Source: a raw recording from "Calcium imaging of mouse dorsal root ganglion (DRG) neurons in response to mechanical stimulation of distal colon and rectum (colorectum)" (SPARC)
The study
Colorectum, spinal nerves and T12 to S1 DRGs are removed together and kept in warm Krebs solution. Ganglia are imaged while the attached colorectum is distended, sheared by fluid flow or exposed to chemicals, to characterise its sensory neurons and where they lie.

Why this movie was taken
It is one of many recordings made across ganglia and stimuli. It shows the T12 DRG of mouse 20200124 (female, 14.8 weeks, saline group). The file name indicates mucosal shear (fluid flow along the lining; 20-30 ml/min in the record); onset is not recorded. VGLUT2 neurons express GCaMP6f (brighter when calcium rises); few serve the colon. Top: widefield fluorescence, reduced in size. Bottom: same field, aligned, each spot's rise over baseline relative to its surroundings (black none, white 4%), lightly smoothed; field-wide changes are hidden, and focus shifts, movement or debris can light it up. Rings or crescents on tissue shifts are probably dust. 175 frames, 0 to 34.8 s, one kept in 12 of 2100, so brief events can be missed. Scale not recorded; the record's pixel size and frame rate do not fit this file.

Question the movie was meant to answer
Do any neurons in this ganglion change their calcium signal during the shear recording, and if so where and when?

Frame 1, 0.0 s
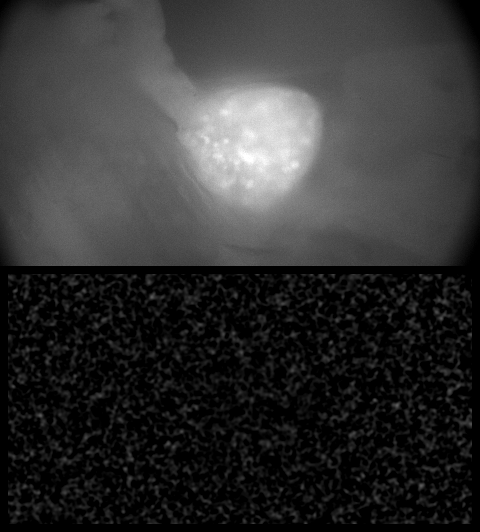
The T12 dorsal root ganglion holds the cell bodies of sensory neurons, each with one axon branch running to the periphery and another to the spinal cord. From other work, colonic afferents in thoracolumbar ganglia reach the gut through the splanchnic nerves and are a small minority among neurons serving skin, muscle and other viscera. Flow along the lining should deform mucosal endings. If a fibre fires, spikes can travel up its axon and invade the soma, where voltage-gated channels admit calcium and GCaMP6f brightens within a fraction of a second, then fades more slowly. The experiment therefore reads a distant stimulus at the cell body, and a responder should appear as one soma-sized spot, probably alone.

At this moment no neuron stands out as active. The ganglion glows as a compact body joined to a paler strand, probably nerve or root, and brighter spots, probably individual somata, gather near that junction and across the lower half. Their brightness may reflect reporter expression, resting calcium or shallow depth, so it does not show firing; the haze is likely deeper, out-of-focus cells. The relative-rise map holds only faint speckle, equally outside the ganglion, consistent with noise. Whether flow has begun is unknown.

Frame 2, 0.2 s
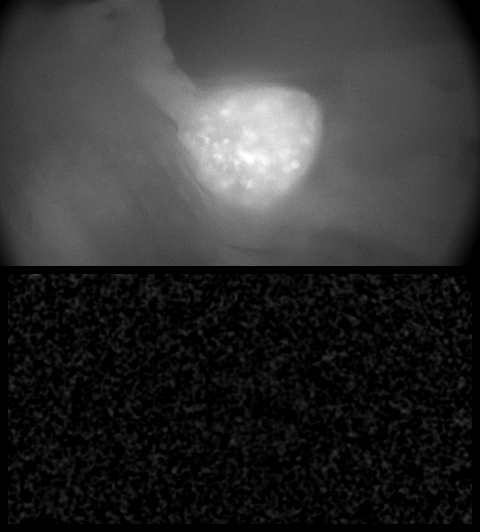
The ganglion's neurons stay quiet across this fifth of a second: no soma shows a calcium rise that stands out, and the same bright cell bodies near the strand junction and in the lower half keep their places and relative brightness. The faint speckle in the relative-rise map has rearranged rather than persisted, and it is no stronger over the ganglion than over the tissue around it. A GCaMP6f transient in a soma usually outlasts a gap this short, so a real responder should hold its position from one frame to the next, and nothing here does.

This silence does not tell us whether the colon's endings are insensitive to shear. Flow may not have started, and sparse firing in one deep neuron could add too little calcium to show through the haze. For now these frames serve only as a resting reference.

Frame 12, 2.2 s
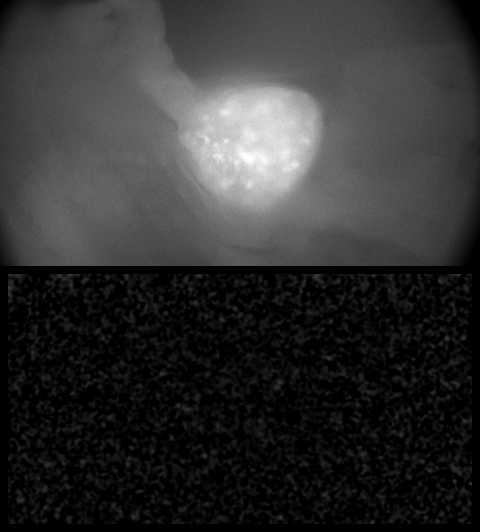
The ganglion's neurons remain at rest through two more seconds: no soma gains calcium and holds it. The bright cell bodies near the strand junction and in the lower half keep their pattern, and the relative-rise map still shows only shifting speckle. One slightly brighter patch over the upper part of the ganglion is no stronger than patches over the surrounding tissue, so I would not call it a cell.

This stretch says more than the earlier fifth of a second. A neuron firing steadily at a fair rate would probably stack calcium from successive spikes and stand out by now, so none of the resolvable cells seems to be doing that. Isolated spikes could still go unseen, as could a neuron already active during the baseline. The ganglion also stays in place, so any later localised rise could be compared with a stable reference. Whether fluid is yet moving over the colon lining remains unknown.

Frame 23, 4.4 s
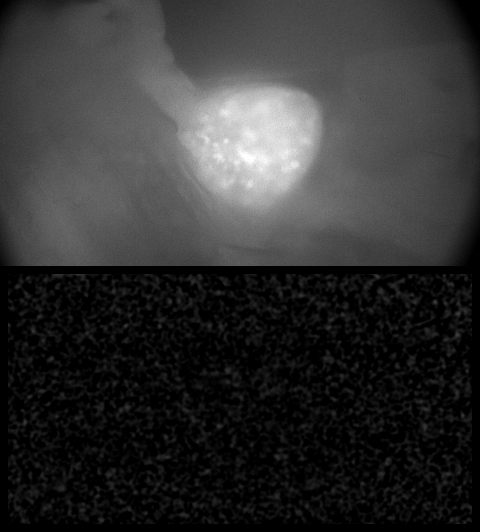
The ganglion's neurons are still at rest at 4.4 s: no soma has gained calcium and kept it over these two seconds, and the bright cell bodies near the strand junction and in the lower half hold their pattern. The slightly brighter patch noted over the upper ganglion at 2.2 s has not persisted, which supports reading it as noise. The remaining speckle in the relative-rise map keeps rearranging, on and off the ganglion alike.

Neither a sustained discharge nor a gradual build-up of calcium is therefore apparent in any resolvable neuron so far. If flow is already running, the visible cells may simply not supply shear-sensitive colonic endings, which would be unsurprising given how few T12 neurons serve the colon. If flow has not begun, this is only baseline, and the frames cannot separate the two.

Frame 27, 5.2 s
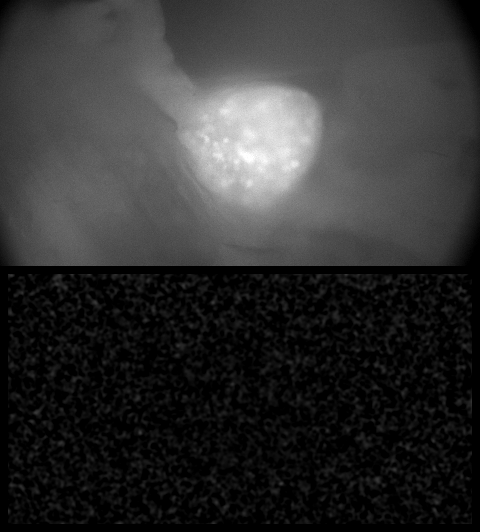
The ganglion's neurons remain quiet through this further 0.8 s, but the whole preparation moves. Between 4.8 and 5.0 s the ganglion, its strand and the surrounding tissue shift together by roughly a tenth of a soma's width and stay there at 5.2 s. No soma shows a calcium rise that builds with it.

Two faint spots in the relative-rise map, one at the ganglion's far margin and one among the lower cell bodies, barely exceed the speckle and span the shift, so moving edges or noise explain them better than firing.

The shift matters because the ganglion is still tied to the gut by nerve. In distension recordings of this same ganglion, the preparation moves the same way in steps of about 5 s that grow in size, as expected if loading the gut tugs or tilts the preparation. The jump here could therefore mark the start of flow, although a bump or pump artefact would look the same and other shear recordings of this ganglion show no such jump.

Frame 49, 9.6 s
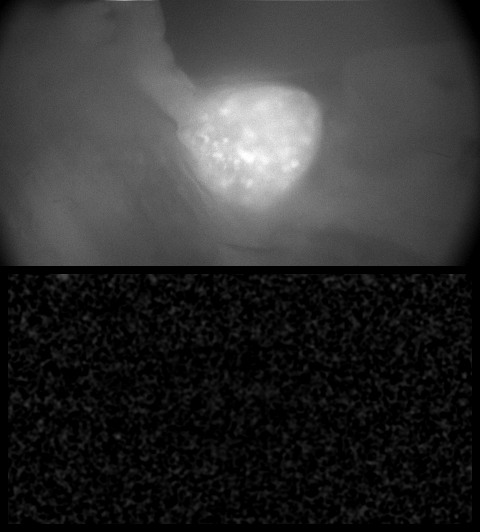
One neuron may be starting to gain a little calcium, although nothing strong happens over these 4.4 s. A faint, soma-sized signal appears from about 8 s inside the ganglion on the side away from the strand, reaches roughly 0.6 to 0.8 percent at 8.6 s and has weakened by 9.6 s. The rest of the relative-rise map is shifting speckle, no stronger over the ganglion than around it.

The preparation holds its displaced position throughout and the bright cell bodies keep their shape and brightness, so neither movement nor focus readily explains a change confined to one spot. A short, weak discharge in a deep soma, diluted by haze, is a fair guess. It is close enough to the noise that recurrence in the same place is needed.

Several seconds give even a slow discharge time to accumulate somatic calcium, so sustained firing in the other well-resolved cells looks unlikely. Single spikes or deep activity remain possible. If the shift at 5.0 s marked flow, this cell lags it by about 3 s.

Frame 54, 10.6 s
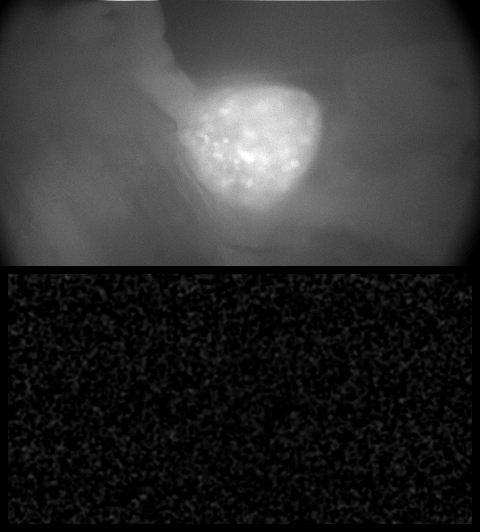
The weak signal on the side away from the strand is still there, and slightly rising again, through this further second. It had sunk to about 0.2 percent near 9.6 s and recovers to roughly 0.4 percent by 10.6 s in the same place. Taken alone that would be indistinguishable from speckle, but return to one soma-sized spot is what a neuron resuming a sparse discharge would give.

No other soma gains calcium. The bright cell bodies near the strand junction keep their shape and brightness and the preparation stays where it settled after 5.0 s, so there is no sign of a new shift in depth or position. At this size, isolated spikes in a deep cell, slow calcium handling and noise cannot be separated.

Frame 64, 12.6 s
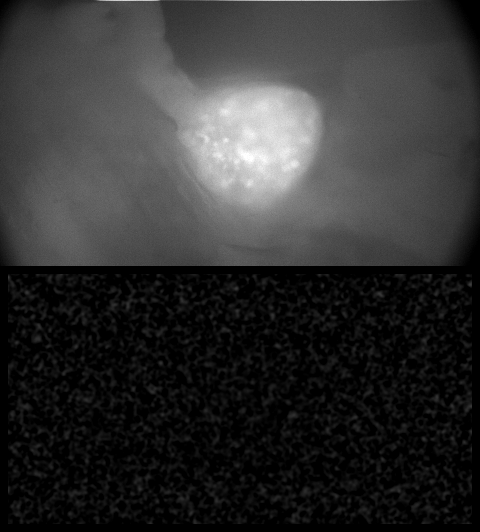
One neuron now probably holds slightly raised calcium. The faint, soma-sized spot inside the ganglion on the side away from the strand, close to a bright soma, keeps its place and strengthens to about 0.6 to 0.7 percent between 11.6 and 12.6 s. Surrounding speckle keeps rearranging, so this persistence argues against noise.

The preparation is still and the bright features nearby do not change shape or brightness, so a focus change is a poor explanation for a rise at one spot. The rise has no sharp onset. Slow or sparse firing could produce it, as could a stronger discharge in a deep soma blurred by overlying cells, or calcium entering or being released without spikes.

The neuron's link to the gut remains unknown. Splanchnic mucosal afferents are rare in the mouse, about 1 percent of the afferents recorded from that nerve (PMC6288476), so any single T12 cell is far likelier to serve something else unless its timing ties it to the flow.

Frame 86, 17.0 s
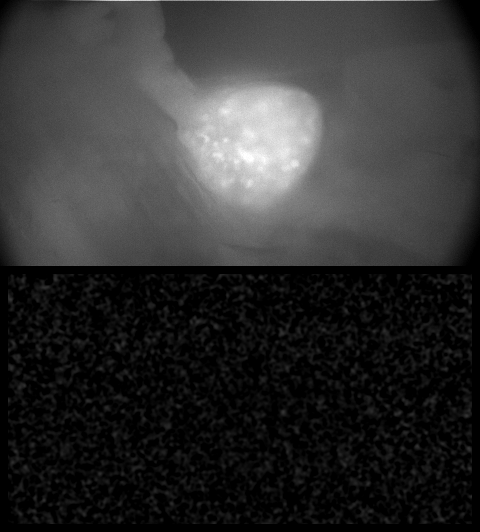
One weak calcium signal ends and another begins over these 4.4 s. The faint spot seen at 12.6 s holds until about 13.6 s and is lost by 14 s. Having lasted, with dips, for nearly 6 s while the tissue lay still, it was probably a real but small elevation that the cell then cleared, rather than noise.

A second spot then appears a soma's width nearer the strand. It lifts out of the speckle from about 15.8 s, holds near 0.3 to 0.4 percent, and reaches about 0.6 percent at 17.0 s. Its separate position suggests a neighbouring neuron, not the first one firing again. Its rise is gradual, so no single spike can be picked out.

The speckle is if anything weaker over the bright ganglion than around it, so a strong discharge in any other superficial soma should stand out, and none does. This second cell starts about 11 s after the preparation shifted, a long delay for a direct response to flow onset.

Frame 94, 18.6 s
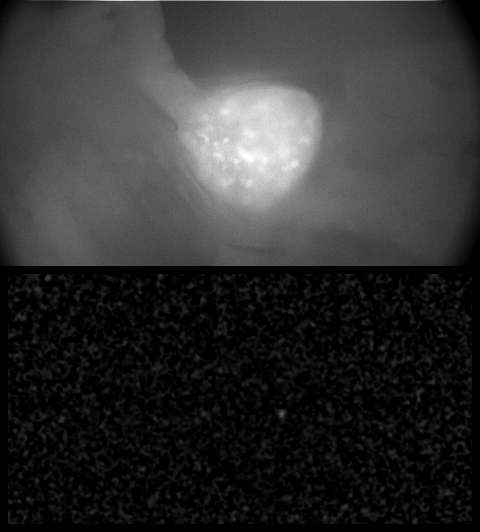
One neuron now very probably has rising somatic calcium: a single soma-sized spot, inside the ganglion on the side away from the strand and beside a bright cell body, strengthens in place over 1.6 s. It roughly doubles from its faint level at 17.0 s, is distinct by about 17.6 s and reaches a little over 1 percent by 18.2 to 18.6 s.

The rise is small and builds gradually. In lumbosacral ganglia prepared this way, single spikes give separate somatic transients up to about 4 Hz, and at 8 Hz they fuse into a raised level (PMC6513768). A smooth ramp therefore suggests firing too fast to resolve, with haze diluting it, or slower calcium entry or release that no spike record here can exclude.

The preparation does not move, and the brightest somata show no matching rise, which favours calcium over a focus change. Sparse colonic innervation would fit so few active cells, but with flow onset unrecorded, shear-evoked and spontaneous activity cannot be separated.

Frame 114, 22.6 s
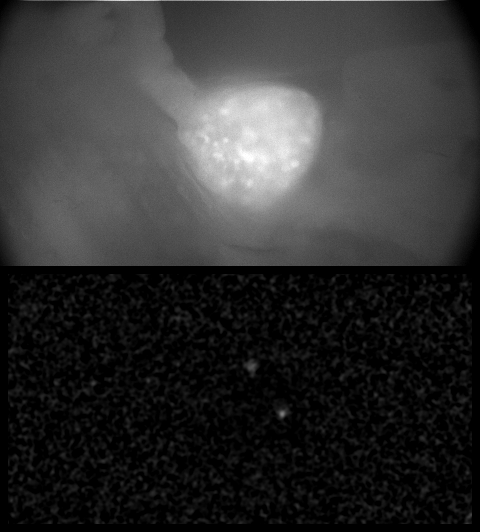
Two neurons now have raised somatic calcium. The first soma, on the side away from the strand, dips slightly around 19.2 and 20.2 s but never returns to background, then climbs to about 2 percent by 21.0 s and holds there to 22.6 s. Four more seconds in one place make noise unlikely, and the plateau suggests that calcium entry and clearance have come into balance.

A second signal, in the upper ganglion near its margin, is first hinted at around 20 to 20.6 s, sinks at 21.4 s, then is clear by 22.0 s and reaches about 1 percent at 22.4 to 22.6 s. It is more than half as wide again as the first, so it probably comes from a larger or deeper, out-of-focus soma, or from several neighbours.

The staggered starts could reflect endings with different thresholds under a shared stimulus, or independent spontaneous firing. The tissue is still and the brightest somata show no matching changes, which argues against a focus shift. Without a flow onset, shear remains an unproven cause.

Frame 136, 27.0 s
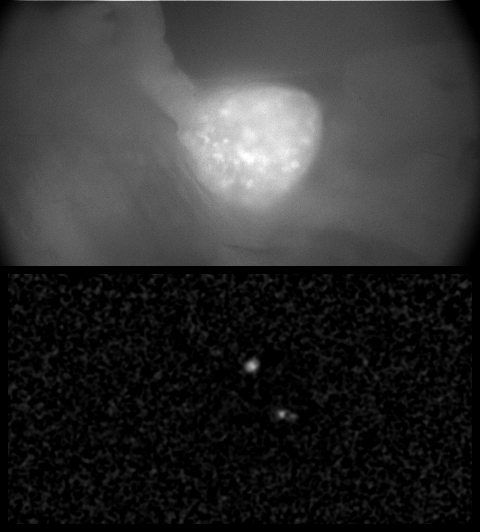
The second neuron, in the upper ganglion, loads calcium in repeated episodes, while the first holds a nearly steady elevation. The upper signal falls close to the speckle by 23.4 to 24.2 s, climbs back to about 1.5 percent by 24.8 s, then jumps within about 0.4 s near 26.0 s and approaches 3 percent at 27.0 s, now the strongest in the ganglion. A one-frame dip at 25.6 s is too brief for calcium to clear and refill. Separate bursts with clearance between them would fit. The first soma stays near 2 percent and peaks at about 2.5 percent around 26.6 s.

The weak spot beside the first soma, farther from the strand, returns from about 25.6 s and is distinct at 27.0 s, in the place where a faint signal lasted from 8 to 14 s. This is probably the same neighbouring neuron active again.

Between 26.6 and 27.0 s the whole preparation slides most of the way back to its starting position. All three rises began before that, so it did not create them. If the displacement of roughly 22 s reflected flow, the load has just come off.

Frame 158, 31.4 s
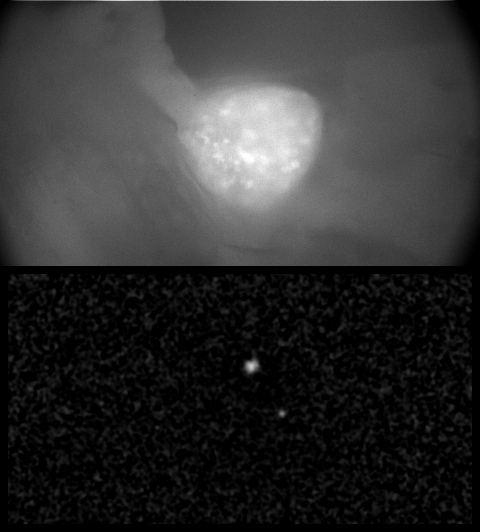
The upper neuron sustains its calcium load while the other two signals decline. Its soma stays bright through these 4.4 s, apart from a dip of about a quarter around 28.6 to 29.0 s that refills within half a second, and ends slightly above 3 percent. Its bursts now probably come too close together for calcium to clear between them, with one short pause.

The first soma weakens from its peak to a little under 2 percent, which suggests slower firing, with removal now exceeding entry. Its neighbour stays raised until about 28.8 s and is lost by about 29.8 s. The preparation barely moves after 27.2 s, so these declines are not the tail of the shift.

The upper neuron thus stays loaded for more than 4 s after the preparation slid back. If that slide marked the end of flow, this is an after-discharge, slow clearance or activity unrelated to flow, rather than an ending simply following the stimulus. Divergent courses in two neurons would equally suit independent spontaneous firing.

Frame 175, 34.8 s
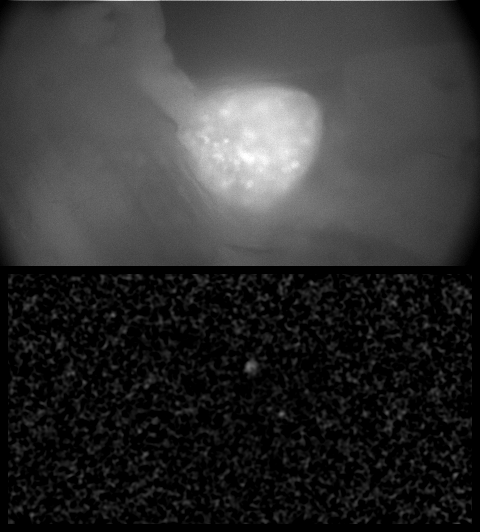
The upper neuron is now losing its calcium load. Its soma stays near 3 percent until about 32.6 s, then dims steadily to under 2 percent at 34.8 s. Firing has probably slowed or stopped, letting pumps and exchangers remove calcium faster than it enters. Speckle is stronger across the whole field in the last frame, so the final value is uncertain, but the decline began before that.

The first soma declines too, from a little under 2 percent at 31.4 s to about 1.2 to 1.6 percent from 33 s on, where it flickers without reaching background. Its neighbour flickers weakly around 33 to 34.5 s, too faintly to count as a third episode.

Over the recording, two neurons show credible calcium rises, from about 16 and 20 s, and a neighbour probably shows two weak ones, at about 8 to 14 s and 25.5 to 29.5 s. The brightest somata show no matching changes during the long still period when these signals arose, so movement or focus explains them poorly. Without a recorded flow onset or a repeated stimulus, shear remains a plausible but unproven cause.

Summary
Sensory neurons in the T12 ganglion report distant stimuli through spikes that travel up their axons, admit calcium at the soma and brighten GCaMP6f. For the first 8 s no neuron shows a convincing rise. A weak signal of under 1 percent then lasts from about 8 to 14 s on the side away from the strand. From about 16 s a neighbouring soma, slightly nearer the strand, gains calcium, reaching 2 percent by 21 s and about 2.5 percent near 26.6 s. A broader signal in the upper ganglion emerges at about 20 to 22 s, falls almost to the speckle by 24 s, then climbs to about 3 percent between 27 and 32.6 s with one brief dip near 29 s. The weak neighbour returns from about 25.5 to 29.5 s. By 34.8 s both main signals are weaker but still present. The whole preparation shifts by about a tenth of a soma between 4.8 and 5.0 s and slides most of the way back between 26.6 and 27.0 s. Repeated firing competing with calcium clearance probably explains the time courses, though no spikes were recorded. Most neurons show no detectable change.

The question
The movie answers this partly. Two neurons, or one neuron and a small deep group, very probably change their calcium signal: the first on the side away from the strand from about 16 s, the second in the upper ganglion near its margin from about 20 s. A third, beside the first, probably changes weakly and twice. Frames at 0.0 and 4.4 s show quiet at all three sites, 22.6 s shows both main signals, and 34.8 s shows both persisting. Their fixed positions, different timing and rise while the tissue lay still argue against noise or movement. Whether shear caused the rises is not answered. Flow onset is unrecorded, no unstimulated control exists, and mucosal afferents are only about 1 percent of those recorded from mouse splanchnic nerve (PMC6288476). Other recordings of this ganglion lean both ways. The upper site also rises in one other shear recording and the weak neighbour's site in another, and neither clearly rises in three distension recordings; but their timing differs each time, and other cells are already active when a distension recording begins, which suggests spontaneous activity. Brief or deep responses could be missed.

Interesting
1. The preparation's shift may be a hidden stimulus marker. In three distension recordings of this ganglion it moves the same way in steps of about 5 s that grow in size, much as a pressure staircase would, so loading the gut probably moves the tissue. Here it stays displaced for about 22 s, from 5.0 to 26.6 s, which could be the flow period. Against this, two other shear recordings show no shift. If the reading is right, the main neurons start 11 and 15 s late and the upper one outlasts the load. Confidence is low to moderate; logging pump and pressure signals with the camera would settle it.

2. The two main neurons have different calcium dynamics: the first rises smoothly and partly declines, while the upper one fluctuates before a long elevation. In lumbosacral ganglia, single spikes stay separate up to about 4 Hz and fuse at 8 Hz (PMC6513768), so smooth ramps could mean fast firing, or slow calcium entry or release without resolved spikes. Neither signal coincides with the brightest resting somata, which may express more reporter or serve other tissues. I am fairly sure of the difference, unsure of its cause. Timed flow steps with intracellular recording and colonic retrograde tracing would test it.

3. The weak signal at 8 to 14 s and the one at 25.5 to 29.5 s come from the same place, so one neuron was probably active twice. Coupling to its active neighbour is a poor explanation, because the first episode ended before that neighbour rose, and neuron-glia coupling was absent in ganglia of 3-month-old mice, close to this animal's age (PMC9916822). Sparse firing of its own is likelier. Confocal imaging at that depth would show whether it is a separate soma.

